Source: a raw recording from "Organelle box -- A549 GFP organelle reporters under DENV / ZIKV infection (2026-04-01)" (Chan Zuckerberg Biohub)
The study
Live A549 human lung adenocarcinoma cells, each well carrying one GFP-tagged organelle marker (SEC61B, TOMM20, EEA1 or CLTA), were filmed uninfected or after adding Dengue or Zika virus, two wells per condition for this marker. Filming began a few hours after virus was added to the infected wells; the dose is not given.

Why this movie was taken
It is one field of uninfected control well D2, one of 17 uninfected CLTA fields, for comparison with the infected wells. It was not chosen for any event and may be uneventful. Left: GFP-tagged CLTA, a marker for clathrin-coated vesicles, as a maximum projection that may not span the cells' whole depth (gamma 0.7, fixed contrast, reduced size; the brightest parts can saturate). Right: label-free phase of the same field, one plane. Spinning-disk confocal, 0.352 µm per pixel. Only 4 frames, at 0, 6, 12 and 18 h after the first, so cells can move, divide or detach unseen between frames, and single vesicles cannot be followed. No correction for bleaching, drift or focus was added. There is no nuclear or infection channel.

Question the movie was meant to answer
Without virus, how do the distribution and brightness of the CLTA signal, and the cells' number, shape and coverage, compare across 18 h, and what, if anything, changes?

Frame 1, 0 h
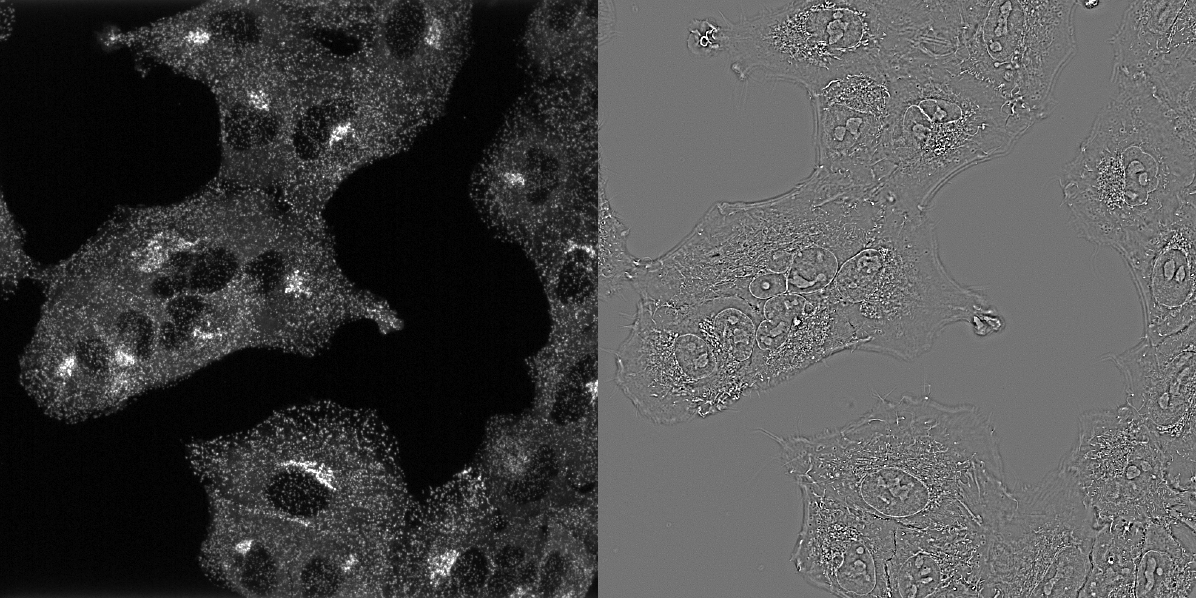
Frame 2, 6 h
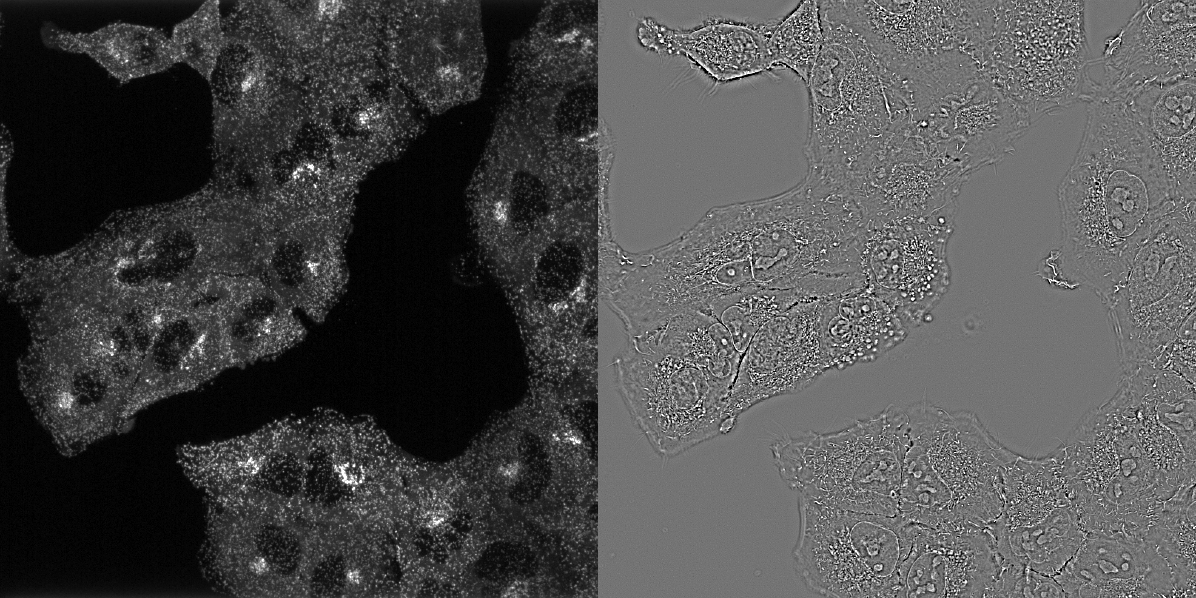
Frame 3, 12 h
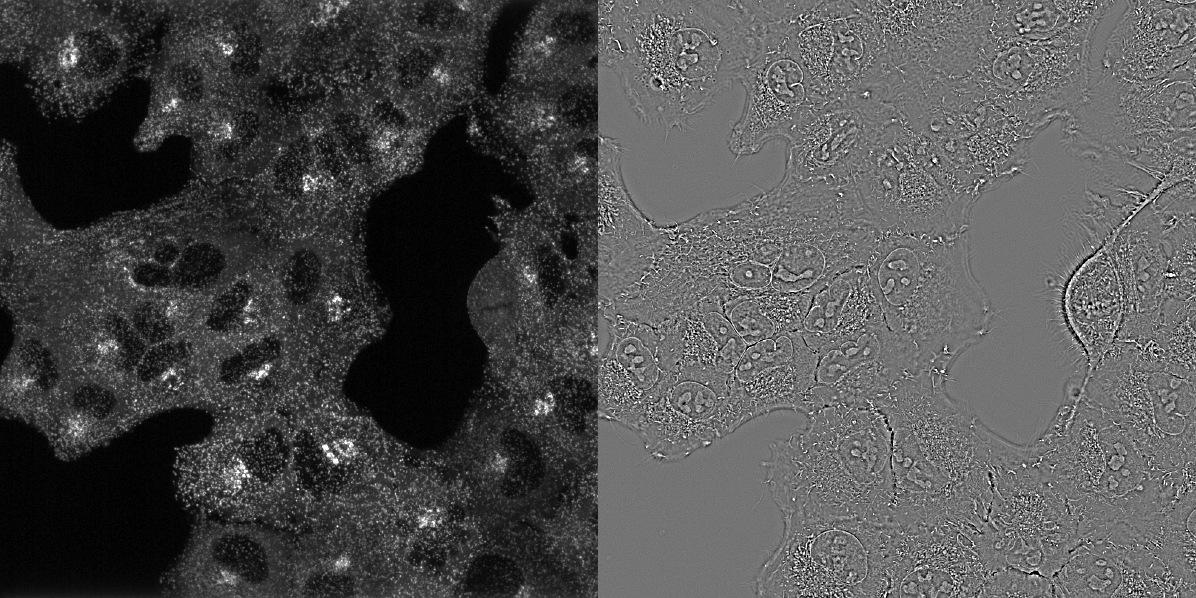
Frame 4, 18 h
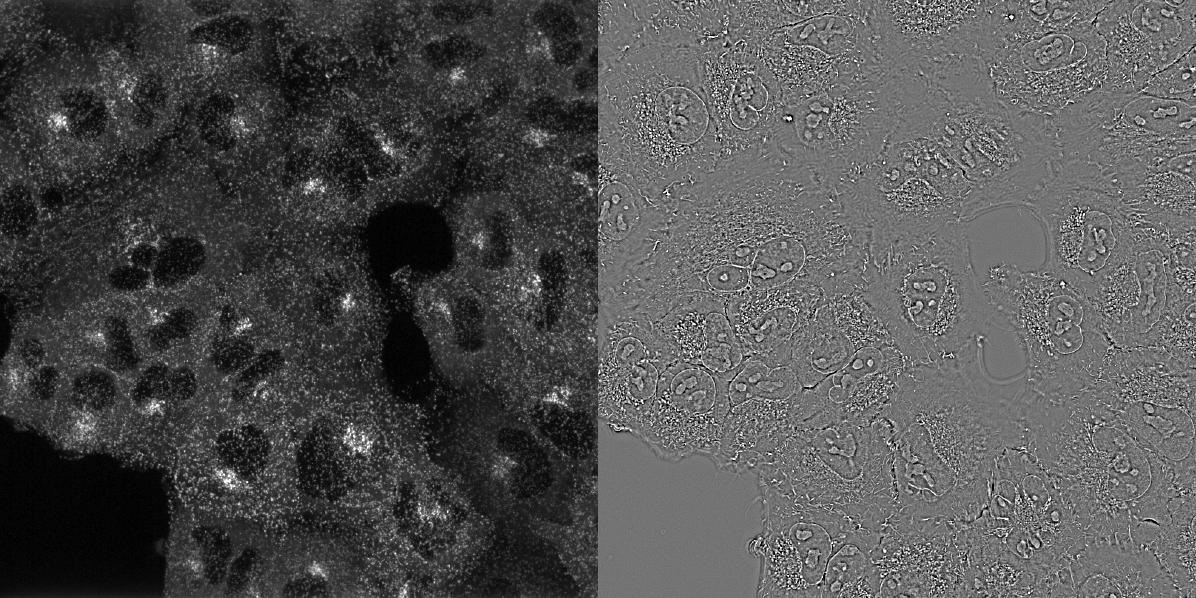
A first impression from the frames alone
CLTA sits on two star-shaped foci in a flat cell that still keeps a compact CLTA cluster. Seen: at 6 h two small foci with radiating lines lie about 9 µm apart. The nuclear shadow is gone, the haze is even, distinct puncta are less than half as dense as in a neighbour, and a compact cluster remains. At 12 h two interphase nuclei with clusters lie there and no foci remain. Established: clathrin joins the mitotic spindle in other human cells. Inference: this is early mitosis with clathrin already at the poles. It is unusual that polar CLTA, loss of the nuclear shadow and loss of puncta precede both rounding and cluster dispersal. This could mean that spindle recruitment and Golgi disassembly are uncoupled in these flat cells. Mitosis and division are inferred from separate frames.

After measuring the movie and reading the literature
Clathrin marks spindle-like poles beside a kept cluster
In one uninfected lung cancer cell, tagged clathrin forms two star-shaped spots that look like the poles of a forming division spindle while its usual bright cluster is still in one piece, most simply a snapshot of a normal cell starting to divide.

What decides this case cannot be run here: no DNA, tubulin, envelope or TGN label exists, and frames are 6 h apart. Mitosis, its stage and the order of events are inferred.

What is seen is one cell. At 6 h, at the gap edge, two CLTA foci with straight rays lie 8.7 µm apart above a separate bright cluster. The cluster is one piece at three of four thresholds (93% one piece at the fourth); its area is within the interphase range at 2.2x the local median (31 against 23-55 µm²) but just below it at 3.0x (13 against 15-37). No other nuclear shadow lies within 14 µm to own it.

Three parts of the first reading weaken. The nuclear shadow is reduced, not gone: 0.70, against 0.19-0.41 for interphase nuclei and 1.21-1.27 for three spindle cells. The puncta deficit matches what lies over interphase nuclei (3.1-5.5 against 0-11.1 per 100 µm²), so it says nothing of mitosis. And one edge has intermediate phase contrast, so rounding may have begun.

The best reading is still an ordinary cell in late prophase or early prometaphase. Phase shows coarse granules without envelope or nucleoli, and two nuclei with clusters lie there at 12 h. A cell in well D1 shows two similar foci, 10.9 µm apart, where an interphase nucleus lay 6 h earlier; its cluster is broken up.

Among seven spindle-like cells scored by eye, the cluster is essentially one piece in 2, broken in 2 and small or absent in 3. This is compatible with poles first and cluster breakup later, but the other one-piece cluster is in a raised cell with a spindle, and an end-on spindle-like cell keeps much bright material. The cells do not form one tidy order. Uncoupling, or anything special to flat cells, is not shown; a short lag suffices.

The maximum projection is unlikely to make rayed pairs, but it can overlay a cluster from another depth and distort shadow and puncta values.

The record has no paper. Nearest is PMC2994903, which cites earlier GFP work placing clathrin on microtubules in early prophase. Coated pits persist in mitosis, and Golgi disassembly is gradual. What remains new is one cell showing polar CLTA beside a one-piece cluster, in mild tension with the by-product idea in PMC2518958. Filming every 1-2 minutes with DNA and TGN labels would test it.

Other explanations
1) True uncoupling, Golgi/TGN disassembly blocked or much delayed: about 5%. For: one-piece cluster. Against: core already slightly small at 3.0x, the similar cell has a broken cluster, and the 12 h site looks normal. Needs minute-scale filming; cannot be run.
2) G2 or early prophase cell, envelope still intact, clathrin on separated centrosomes: about 7%. For: residual shadow (0.70) and nucleus-like puncta density. Against: no visible envelope or nucleoli in phase; haze above all five nuclei measured. Needs a DNA or lamin label; cannot be run.
3) Cluster belongs to an overlapping neighbour: about 3%. Against: no nuclear shadow within 14 µm, no boundary. A neighbour outside the top edge cannot be fully excluded.
4) Telophase or re-forming daughters: about 2%. Against: no furrow or paired shadows.
5) Projection, saturation, noise or excerpting: under 2% for the foci, which are below saturation and have a counterpart in well D1. The maximum projection can however stack a cluster from another depth over the cell, hide a partial nuclear shadow under cytoplasm, and miss puncta outside its depth, so shadow and puncta values are weak evidence.
Percentages are judgement and the rivals overlap with one another and with the best reading.

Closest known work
PMC2994903 (passages opened), nearest: says, citing earlier GFP-clathrin work, that light and heavy chains join microtubules as these invade the nuclear lamina in early prophase, stay through anaphase and return to the Golgi after telophase; its own data show CLTA on the U2OS spindle. Same: early spindle CLTA. Differs: A549; passages read describe no one-piece cluster at that moment. What is left as new is only that coexistence, in one cell.
PMC7875487 (passages opened): CLTA knock-in HeLa, clathrin on the spindle; nothing on an early cluster in passages read.
PMC13400153 and PMC3924242 (passages opened): coated pits persist in mitosis, so remaining puncta are expected.
PMC2518958 (passages opened): suggests spindle clathrin might be a by-product of Golgi disassembly; one snapshot cannot test it.
PMC8834581 and PMC5879097 (passages opened): Golgi unlinks in G2 and disassembles further after mitotic onset; Arf1-GTP falls from prophase to metaphase. A gradual process fits a remaining cluster.
PMC5778756 (not opened, search only): microtubule remodelling in flat mitotic human cells.

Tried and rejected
Automatic star detector: not specific (18,630 hits, targets ranked 325 and 335; a check returned no output). Complete loss of the nuclear shadow: rejected (0.70). Puncta loss as a mitotic sign: rejected. Loss of puncta across the whole cell: rejected. "Before rounding": not established. Neighbour owning the cluster: not supported. Flat-cell-specific uncoupling: not supported. Searches found no report of a one-piece clathrin cluster beside early spindle clathrin; coverage is open-licence titles and abstracts only.

